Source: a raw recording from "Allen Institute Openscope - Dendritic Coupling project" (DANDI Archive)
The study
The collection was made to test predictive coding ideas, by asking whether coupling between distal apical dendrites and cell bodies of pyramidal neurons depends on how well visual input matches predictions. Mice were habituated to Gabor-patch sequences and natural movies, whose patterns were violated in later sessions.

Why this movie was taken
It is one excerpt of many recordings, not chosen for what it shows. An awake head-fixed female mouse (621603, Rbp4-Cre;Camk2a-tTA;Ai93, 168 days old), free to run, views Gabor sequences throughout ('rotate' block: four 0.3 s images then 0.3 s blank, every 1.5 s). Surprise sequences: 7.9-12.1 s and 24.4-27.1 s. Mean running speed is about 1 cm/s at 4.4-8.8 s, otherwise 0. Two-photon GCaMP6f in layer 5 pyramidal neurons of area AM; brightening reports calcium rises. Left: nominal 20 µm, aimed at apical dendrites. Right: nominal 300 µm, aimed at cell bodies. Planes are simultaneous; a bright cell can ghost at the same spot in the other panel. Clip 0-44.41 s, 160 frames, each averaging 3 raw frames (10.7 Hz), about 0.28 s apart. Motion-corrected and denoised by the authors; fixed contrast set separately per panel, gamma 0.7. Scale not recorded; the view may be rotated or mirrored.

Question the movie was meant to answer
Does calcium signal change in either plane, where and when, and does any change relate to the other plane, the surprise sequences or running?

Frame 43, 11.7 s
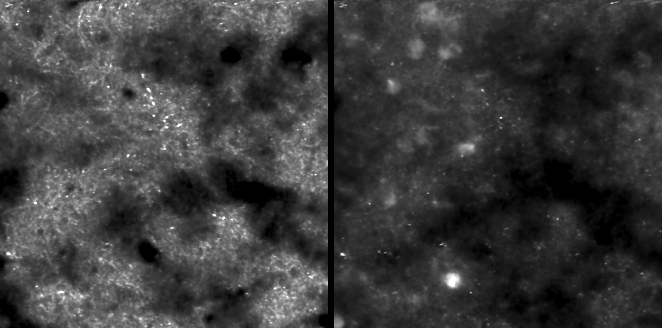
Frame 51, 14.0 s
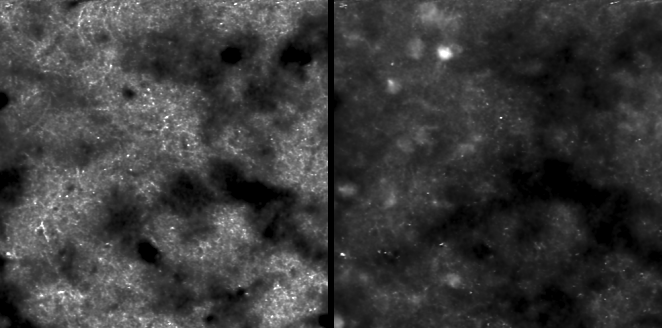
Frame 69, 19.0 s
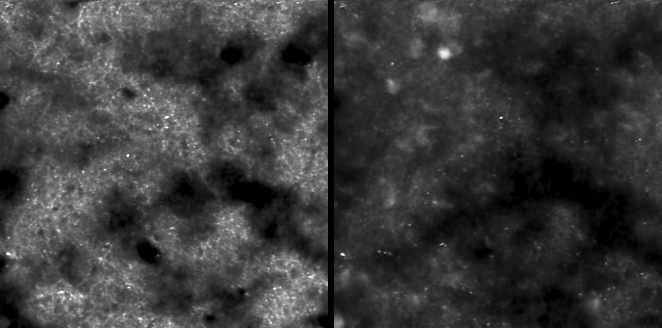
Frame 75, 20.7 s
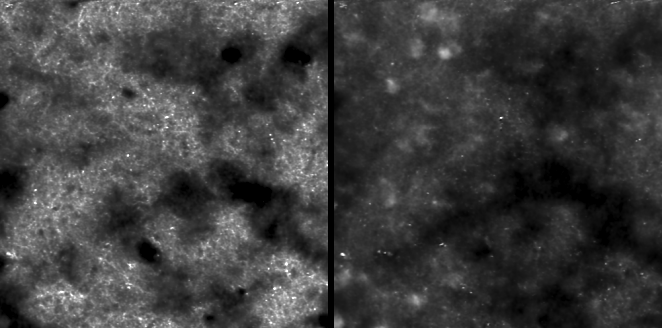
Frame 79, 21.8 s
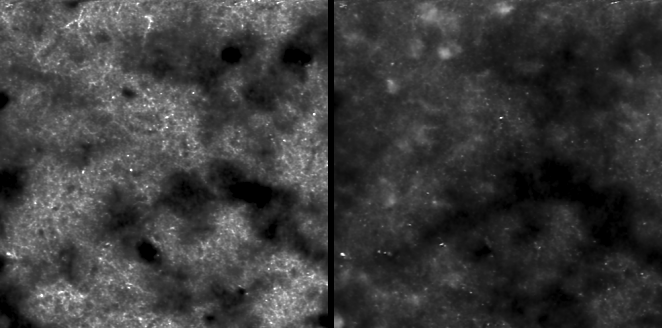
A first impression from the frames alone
One shallow process fires repeatedly along its visible length without a consistent deep partner. Seen: the same process lights at 10.1-10.3, 21.2, 38.5 and 41.6-41.9 s and fades within a few frames. The soma near its matching position is dim at these times, and the process is silent when that soma saturates at 11.7 s. Its length and repetition argue against a ghost of a round soma. Known: dendrites can generate local calcium or NMDA spikes. Inference: either a dendrite with somatically uncoupled events, a branch of a cell outside the deep plane, or an axon. The first would be the rarest, since most layer 5 tuft events elsewhere accompany somatic activity.

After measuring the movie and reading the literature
A repeating shallow nerve branch without visible parent
One thin branch near the brain surface lit up four times in 44 seconds and none of 50 deep spots in view lit with more than two of those, but a second shallow spot 65 pixels away lit with three, so it is more likely part of a cell whose body was not imaged than a branch acting alone.

The deciding tests, tracing the parent cell and raw full-rate data, cannot be run here. What can be shown is this.

A thin shallow process 50-56 px long lights in four events at 10.1-10.3, 21.2, 38.5-38.8 and 41.6-41.9 s and at no other time above 4 robust SD. The images fall on one line and lateral motion is at most 0.1 px. The round soma below peaks at frame 43, when the process is silent, and does not rise at the four events. Bleed-through runs from the process into the deep panel. The observation is right, with two corrections: the 21.2 s event is weaker and partial, and 'unbranched' is unsafe, since a short neighbouring piece lights in 4 of 4.

Of 50 deep spots, none matches three or four events and one matches two, within chance; the same count finds the right soma for a control pair of tuft events. Of 10 other twice-active processes, 8 have an in-view match, though several share a soma or a busy burst. So the lack of a partner is real and somewhat unusual for the clip. It does not show uncoupling: one plane samples few layer 5 somata (established knowledge), and an unseen parent predicts the same.

The best evidence for a wider event is a separate shallow spot 65 px away that rises in 3 of 4. Corrected for choosing three of four, 0 of 140 time shifts and 1 of 300 random event sets match it. Against it, two of its three rises are small, it is silent at 21.2 s, and it rises weakly once when the process barely does. A deep edge patch that first looked like a cut-off parent failed the corrected test (16 of 140) and is withdrawn. That both sites belong to one cell is inference.

The 21.2 s event, small, partial and absent at the remote spot, could be local, but denoising, averaging and low amplitude allow other readings. An axon is also possible, since spines and boutons are not resolved.

Eight days earlier the process shows no event (0 of 1 testable movie). Repeating shallow processes are common (4 of 4 other movies).

In print, layer 5 tuft events in mouse V1 are mostly global and visible at the soma, under 3% branch-specific and smallest in amplitude; rare isolated tuft events are reported in motor cortex. No paper of this dandiset was found. The finding is real but ordinary, and nothing new in kind remains: most likely a tuft dendrite whose parent was not imaged.

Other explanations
1. Somatically uncoupled local events in all four: about 8%. For: 0 of 50 deep spots match three or four events; no deep pixel beats chance (p 0.63 for four, 0.36 for three of four). Of 10 other shallow processes in the clip with two onsets, 8 have an in-view deep spot rising at both (not independent: 3 share soma (61,88), 2 share (230,209), and 3 fire in the busy burst near frame 18), whereas only 1 of this process's 6 event pairs does. So lacking a partner is less usual here, which speaks for this rival. Against: absence is also what an out-of-view parent gives; a distant spot co-fires in 3 of 4; chance matching is common (time-shifted events give a best match of 1-3).

2. Mixed: three larger events multi-site, event 77 local: about 10%. For: 77 is the smallest, partial, and absent at the remote spot. Against: low amplitude, three-frame averaging, denoising, possible axial motion.

3. Axon in layer 1: about 13%. For: thin, fast, could give remote co-active dots. Against: nearly continuous signal along about 50 px; spines and boutons are not resolved.

4. Chance co-activity of an unrelated spot, or parent in view but below detection: about 4%.

5. Crosstalk, motion, display: under 1% for the existence of the events.

Stimulus drive: not decidable from four events (1 of 4 in a surprise block; phases 0.66, 1.33, 0.64, 0.72 s of the 1.5 s cycle). Running was 0 during all four.

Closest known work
Nearest: PMC6974354 (opened at passages; awake mouse V1 layer 5, GCaMP6s/f): tuft transients nearly always global, almost all tuft events visible in the soma, under 3% branch-specific and of smallest amplitude. Same: tuft calcium events, multi-site co-activity, the partial event being the smallest. Differs: identified sparse cells there; unknown parent and area AM here. Left as new: nothing in kind.

PMC6821494 (opened at passages; motor cortex): isolated branch events without trunk activity exist but are rare. Differs in having trunk or soma recorded.

PMC10860604 and PMC10192216 (opened at passages): same lines and stimulus family, but somata and dendrites not from the same neurons; the second says many dendritic ROIs 'likely include many independently active segments of the same neurons'.

PMC13537764 (opened at passages): cites highly independent hemi-trees in early-bifurcating layer 5 cells (Otor et al. 2022, not opened).

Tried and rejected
Deep edge patch (0,240): r 0.73, p 0.03 for one process and p 0.03 for a chosen triplet, but 16 of 140 shifts once the choice is corrected for, and 40 of 300 random sets. Withdrawn as support.

First hit count failed its positive control because its onset rule looked one frame ahead. The repaired count finds control soma (61,88) for events 18 and 32, as does the raw-rise search.

Deep spot (219,274), peaking at 149-150: similar event at 83-84 without process event, only weak rises at 37, 77, 139. Deep spot (85,45) matches 2 of 4, within chance. Shallow spot (221,222): convincing only at 150.

Halves test: lower-right half brighter in 37, 139 and 150, no clear bias in 77 (z 1.5), so the contrast between 77 and 139 rests on the section profile. Event 150 and others contain saturated pixels (8-39), which limits amplitude ratios.

Mask pixels unique to event 37 gave false events at 28-31, next to another process at (130,284); the shared mask was used.

Processing: averaging three raw frames hides spread along the branch and lags under 0.28 s; the authors' denoising could smooth or suppress weak events and so alter the partial event 77 or hide a faint partner. It is unlikely to create four bright lines at one place. The 44 s excerpt leaves few events, so partner statistics are weak.

